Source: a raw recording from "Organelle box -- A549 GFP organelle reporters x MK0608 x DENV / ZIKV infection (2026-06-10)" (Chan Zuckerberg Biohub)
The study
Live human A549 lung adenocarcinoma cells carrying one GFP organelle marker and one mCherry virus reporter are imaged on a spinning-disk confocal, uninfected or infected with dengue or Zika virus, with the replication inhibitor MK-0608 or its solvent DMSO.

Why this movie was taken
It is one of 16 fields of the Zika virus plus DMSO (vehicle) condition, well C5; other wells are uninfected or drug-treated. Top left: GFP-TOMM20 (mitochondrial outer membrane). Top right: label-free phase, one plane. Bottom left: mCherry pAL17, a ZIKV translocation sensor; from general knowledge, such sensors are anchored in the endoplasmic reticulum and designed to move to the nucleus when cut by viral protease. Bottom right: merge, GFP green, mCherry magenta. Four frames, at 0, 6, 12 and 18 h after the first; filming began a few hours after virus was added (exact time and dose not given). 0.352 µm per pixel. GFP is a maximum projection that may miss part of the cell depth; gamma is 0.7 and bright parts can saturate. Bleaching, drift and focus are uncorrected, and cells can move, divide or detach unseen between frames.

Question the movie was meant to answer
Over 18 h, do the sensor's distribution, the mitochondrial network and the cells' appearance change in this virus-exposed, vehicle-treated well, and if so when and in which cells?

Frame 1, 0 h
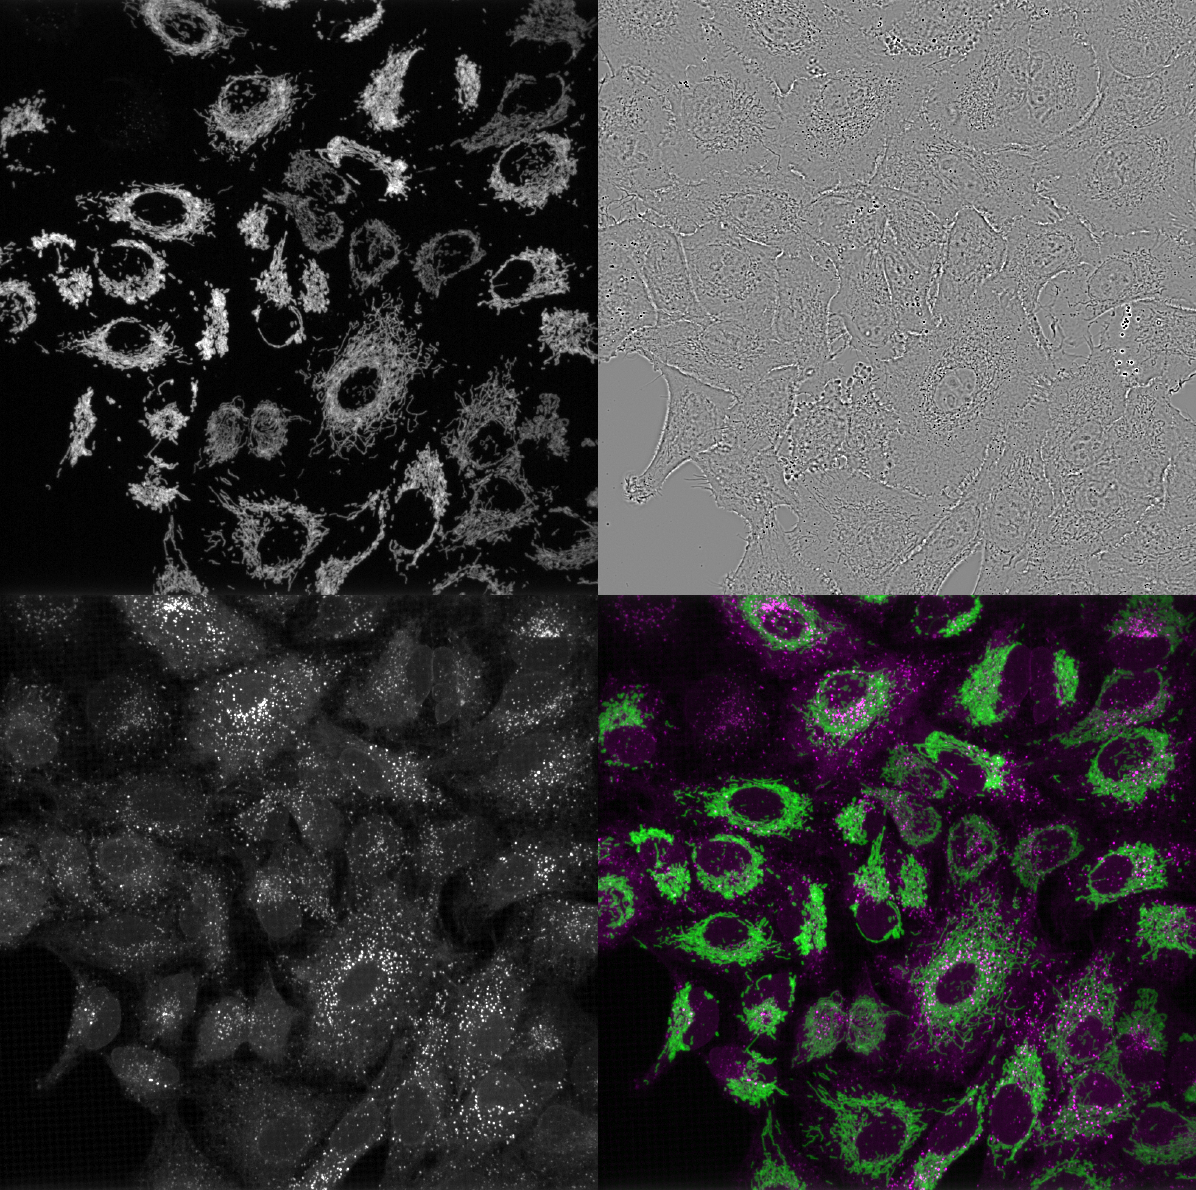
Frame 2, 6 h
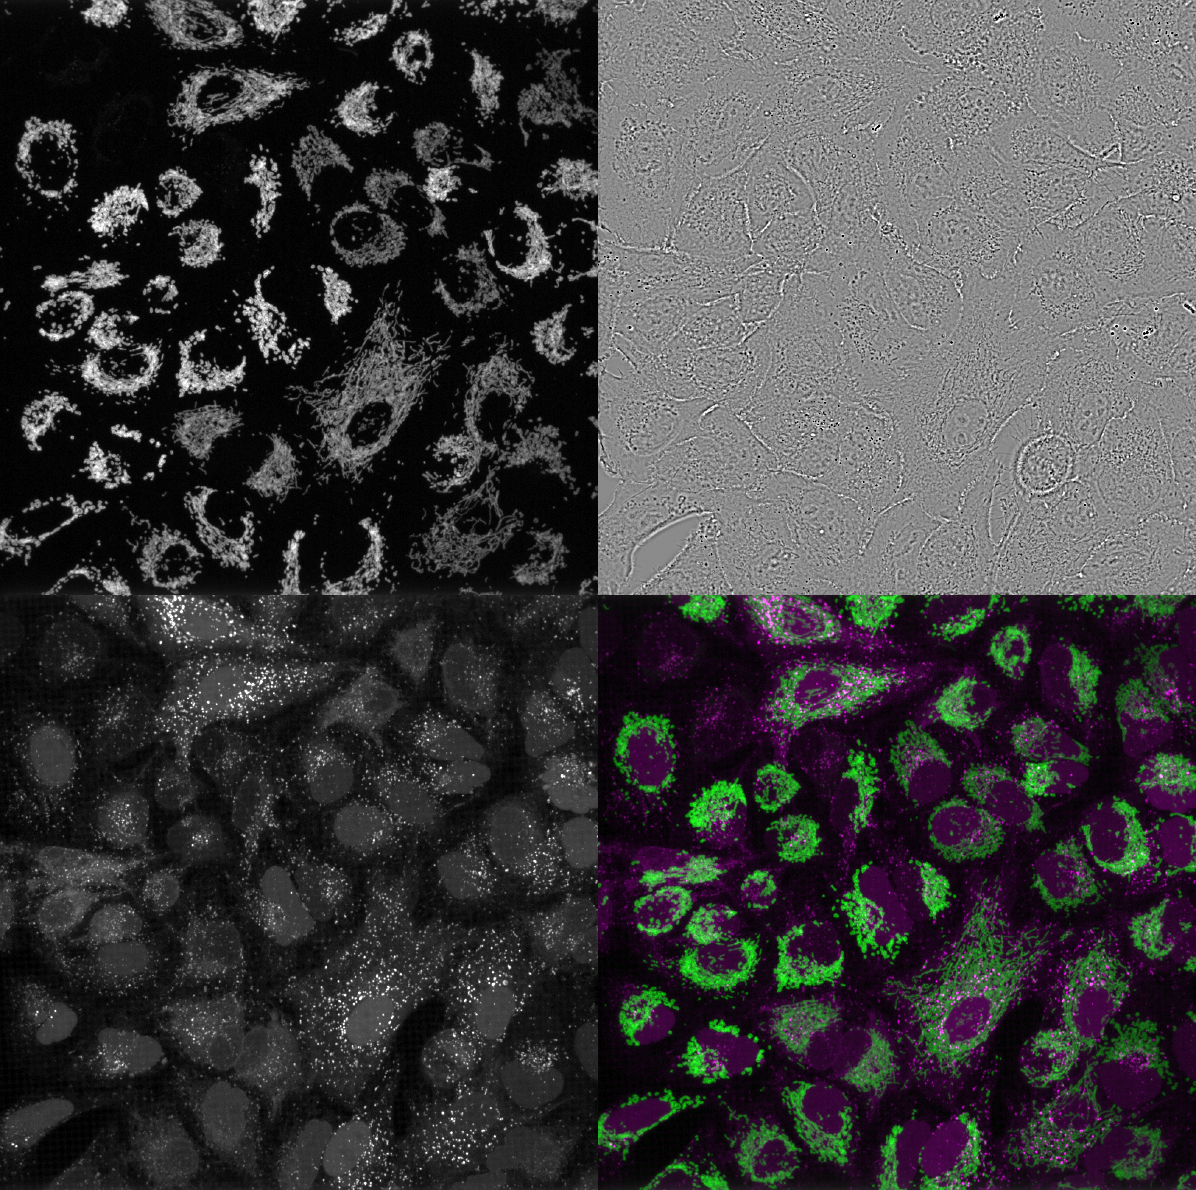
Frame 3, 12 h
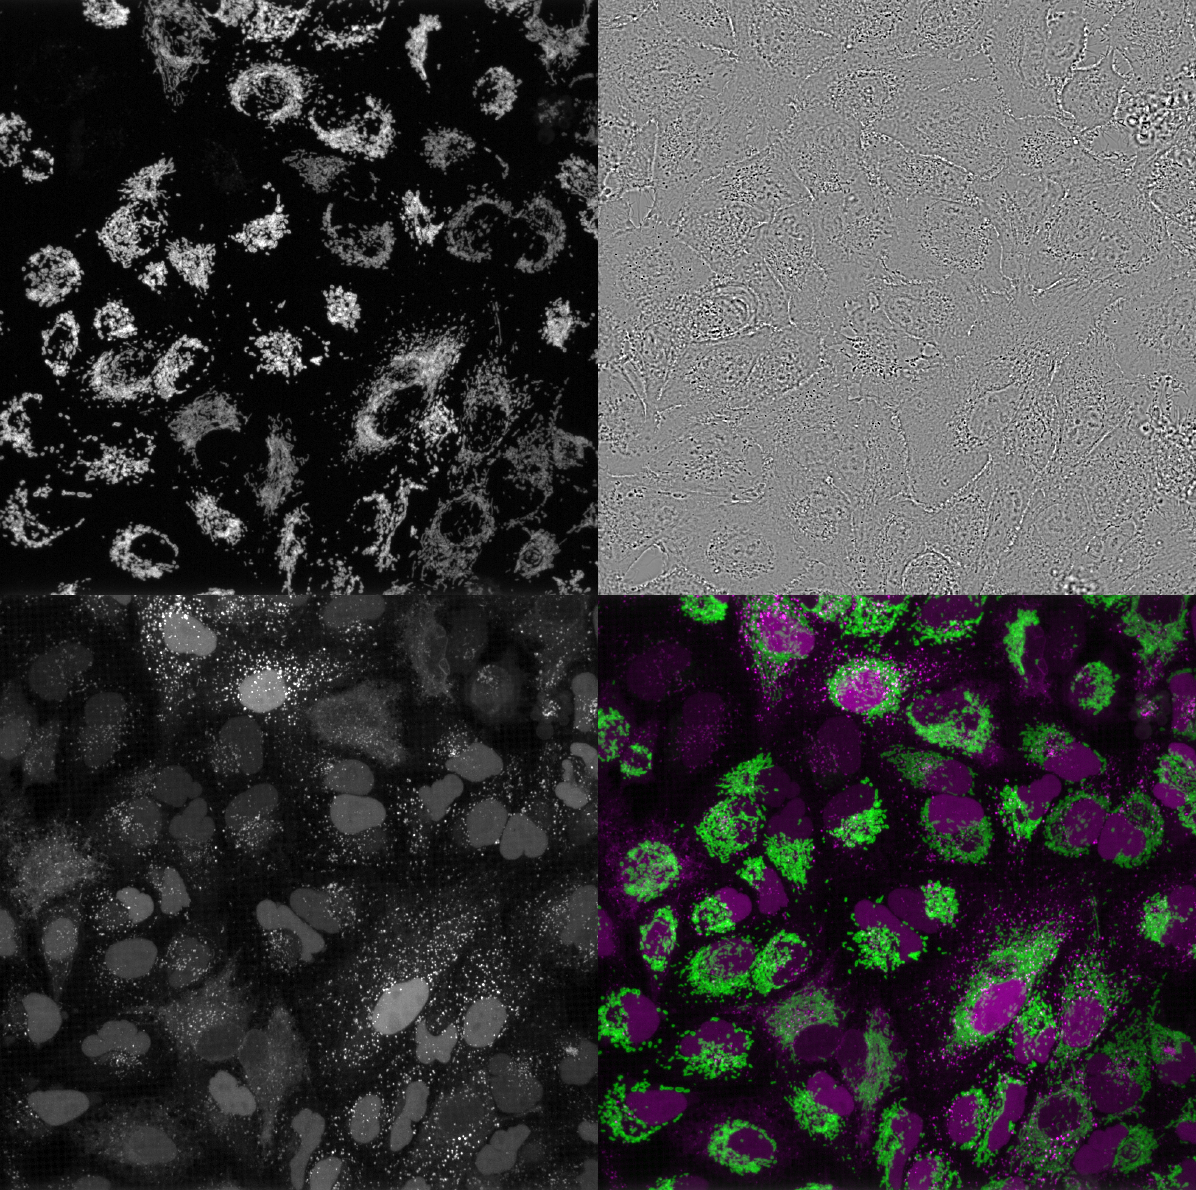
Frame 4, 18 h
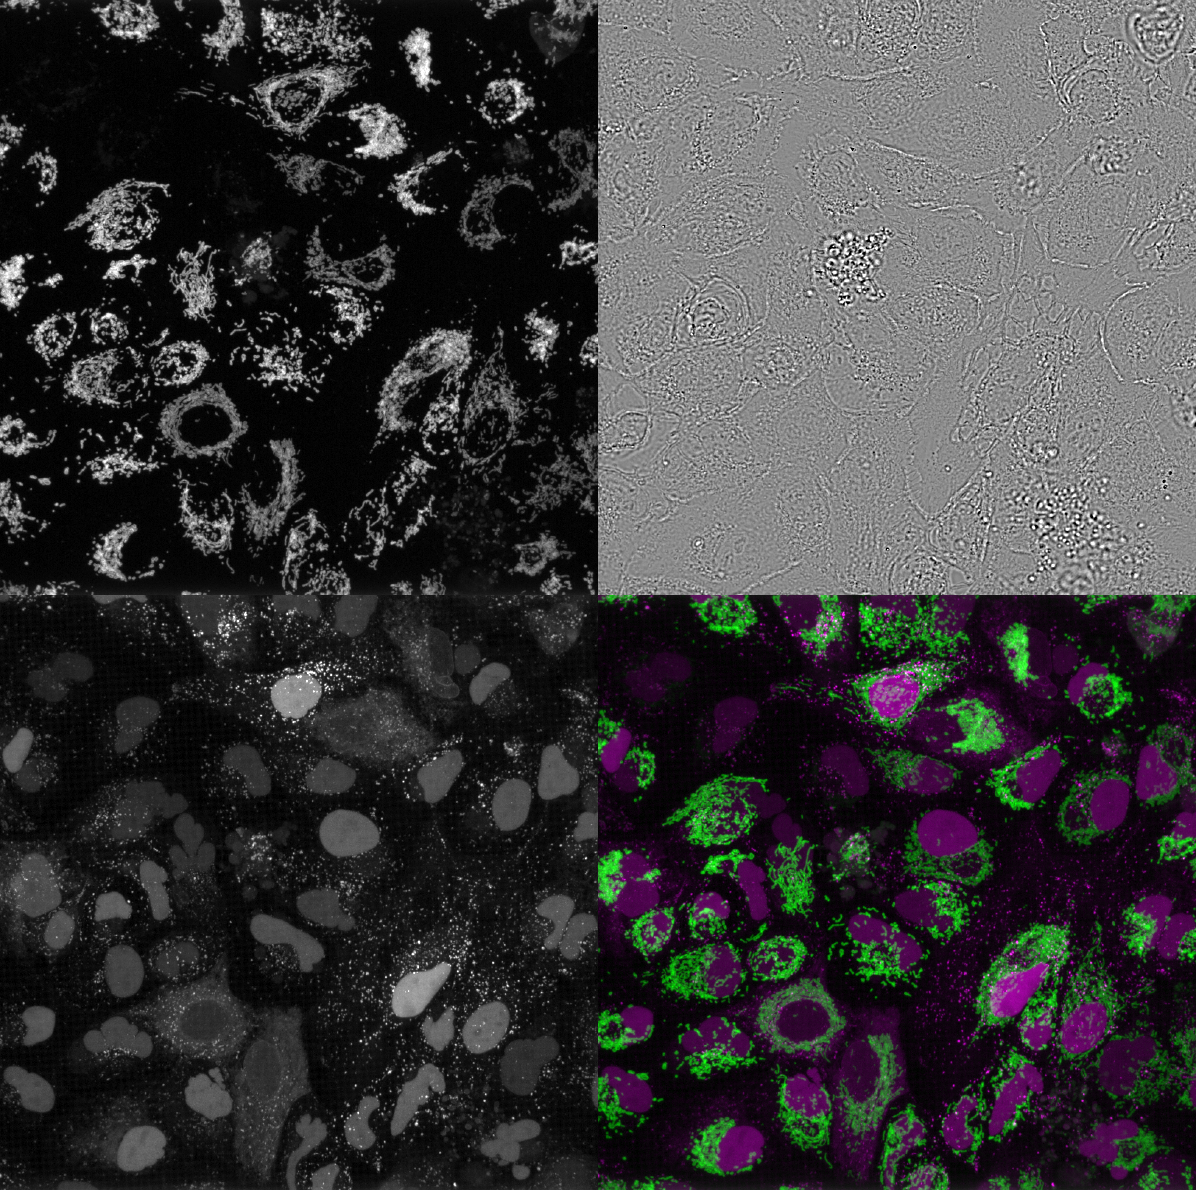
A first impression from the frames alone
Probable sister cells stay sensor-negative together and keep filamentous mitochondria. At 0 h two small cells with matching dim, fine networks lie side by side. A similar pair, slightly apart, can be followed through 6 and 12 h to 18 h. At 18 h both still hold the sensor as cytoplasmic haze around a darker nucleus, while nearly all neighbours have nuclear sensor. Both also keep dense, thread-like mitochondria. Two adjacent holdouts could arise by chance. If they are sisters, they may share an inherited refractory state (interferon response, receptor level, cell-cycle timing) or a sensor copy that is poorly cleaved. The shared dim TOMM20 supports common descent but does not prove it.

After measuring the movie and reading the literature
Likely sister cells both stay sensor-negative
Two neighbouring cells that look as if they had just divided when filming began both kept a Zika infection sensor out of their nuclei (2 of the 4 such cells among 47 counted), but finding two so close is within chance, and the film cannot show that they are sisters or that they resist the virus.

The tests that would decide this cannot be run: no division was filmed, and there is no viral stain or interferon readout. The one kin test that could be tried, asking whether close cells with similar TOMM20 share sensor fate more often, came out negative (0.65 of 57 similar against 0.72 of 123 dissimilar pairs, p=0.89).

What is seen. In this Zika-exposed, vehicle-treated field, 43 of 47 labelled cells have nuclear sensor at 18 h and four do not. Two of the four lie in the lower left-centre. At 0 h what appear to be the same two cells touch, mirror each other and cover 306 and 304 µm². At 6, 12 and 18 h both have sensor-dark nuclei, and they have spread to 760 and 966 µm². Their median TOMM20 is close in every frame, but another statistic differs by 20% at 18 h. The shared sensor state of two of two cells is confirmed; sisterhood is a reasonable inference.

The mitochondrial half does not hold as a distinction. By eye both are fibrous, but measured thread length puts one near the top and the other near the bottom of its neighbours. Several converted cells keep threads. The GFP view is a maximum projection, which can flatten overlapping mitochondria and contribute to dense or matched appearance; it would not by itself make the nuclei sensor-dark.

What is untested is why both stay negative. Four randomly placed negatives would include two this close in 19% of trials, the pair was chosen after looking, and each cell has a converted nucleus nearer than its partner. Across four fields, nuclei under 40 px apart agree more than chance whichever cut is used (p from 0.049 to below 0.001), but the pair is 73 px apart at 18 h. There an excess in my eye labels disappears with measured cuts, and the main field alone shows none. Many of my eye-labelled negatives elsewhere are partly converted (28 of 55 have a ratio of 1.5 or more), so I do not lean on those labels.

The simplest reading is that neither cell was productively infected in time, by chance or through a shared history. An inherited refractory state or faulty sensor remains possible but unsupported. Recent division alone may not protect: one apparently mitotic cell at 6 h seems to give a converted cell by 12 h, an inferred single case.

The record reports no results, and ten searches found no Zika sister-concordance study. The nearest paper opened, PMC9910831, infers shared interferon-responder fate from adjacent presumed sisters, with a fluctuation test. What remains new is a single unproved pair. Frequent imaging from before infection, with endpoint viral staining and comparison against equally close non-sisters, would decide it.

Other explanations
1. Inherited refractory state (interferon programme, receptor level): about 7%. For: probable sisters. Against: no antiviral, receptor or viral readout; among close pairs (<80 px) similar TOMM20, a crude kin proxy, does not go with same sensor class: 0.65 (n=57) vs 0.72 (n=123), p=0.89, and no better at other settings (lowest p=0.19).
2. Local, not inherited: patchy exposure, spread or paracrine interferon: about 10%. For: agreement below 40 px, which also may reflect multinucleate cells or halo overlap. Against for this pair: a converted nucleus lies nearer to each cell than its partner does.
3. Poorly cleaved or non-importing sensor in infected cells: about 4%. For: sisters could share it. Against: no visible sign of infection; no viral stain.
4. Cell-cycle timing: about 4%. For: apparently newly divided. Against: a rounded, apparently mitotic cell at 6 h is followed by a converted cell with similar bright TOMM20 in the same place at 12 h (n=1, identity inferred).
5. Artefact or mistaken identity. GFP is a maximum projection, which flattens overlapping mitochondria and hides the nuclei at 0 h, so it could create apparent matching, mirror shape or dense threads; size reduction and gamma add to this. It is not stated whether mCherry is projected; haze above or below a nucleus would raise, not create, the low nuclear signal. Converted nuclei in the same frames show that focus does not explain the dark nuclei. Main-field median sensor level fell (54, 54, 47, 32) while the uninfected field did not (45 to 56), so bleaching is unlikely. Mistaken identity across a 6 h gap is possible (not quantified).

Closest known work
Nearest opened: PMC9910831 (opened at matched passages). Neighbouring mouse fibroblasts, assumed to be sisters but not proved, often show similar IRF7 translocation after poly(I:C); both presumed sisters responded in only 22.85% of cases, and a fluctuation test supports transient heritability. Same: shared fate inferred from adjacent cells. Differs: interferon response, not virus-sensor negativity. Left as new here: one unproved pair in Zika-exposed A549 cells, with no mechanism.
PMC5676043 (opened at matched passages): in tracked HSV-1-infected cells, cell-cycle position, motility and density predict viral gene expression; 70% of dividing cells show no additional expression after mitosis. Differs: DNA virus; sister concordance not in the passages read.
PMC9640912 (opened at matched passages): ER-anchored, protease-cleaved reporter moves to the nucleus in live dengue-infected U2OS cells from about 8 h. Same sensor principle; no sister analysis in the passages read.
PMC7785723 (opened at matched passages): Zika fragments mitochondria in neural stem and glioblastoma cells; no A549 sisters.
PMC13307960 (not opened; abstract opening): heritable TLR4-dependent gene states in macrophages.

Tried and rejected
- Corrections to my first draft: each cell has one, not two, nearer labelled nuclei (the rank counted the cell itself). The "within about 5%" TOMM20 match holds for medians only. The earlier 15-20 negatives per other field were eye labels: with ratio 1.5 or above are 10 of 20, 13 of 20 and 5 of 15 of them, and 5 of those 55 reach 3.0. The rising nucleus/cytoplasm ratio is not robust.
- Nearest-neighbour label test: main field no excess (0.83 vs 0.84, p=0.72; mutual negative neighbours 0); other fields p=0.002, 0.026, 0.039 by eye label. Proximity and descent are confounded.
- Concordance by distance with ratio cuts: only the under-40 px excess survives; 40-60 px is significant at one cut only (3.0, p=0.007).
- TOMM20 kin proxy: negative. TOMM20 similarity is a weak proxy, so this is not proof of absence.
- Two mitochondrial segmentations: neither sets both cells apart.
- Other two negatives as a second sister pair: possible division between 0 and 6 h, but TOMM20 differs by 18 h (496 vs 642) and a third cell may be the daughter. Undecided.
- Adjacent negatives in field_C_5_3 (already two large cells at 0 h) and field_C_5_11 (not traceable): not counted as sister repeats.
- Area of bright smooth signal at 18 h above 200: 1.3% main, 0.0% uninfected, 0.15% MK-0608, one field each for the last two; checks the conversion readout only.

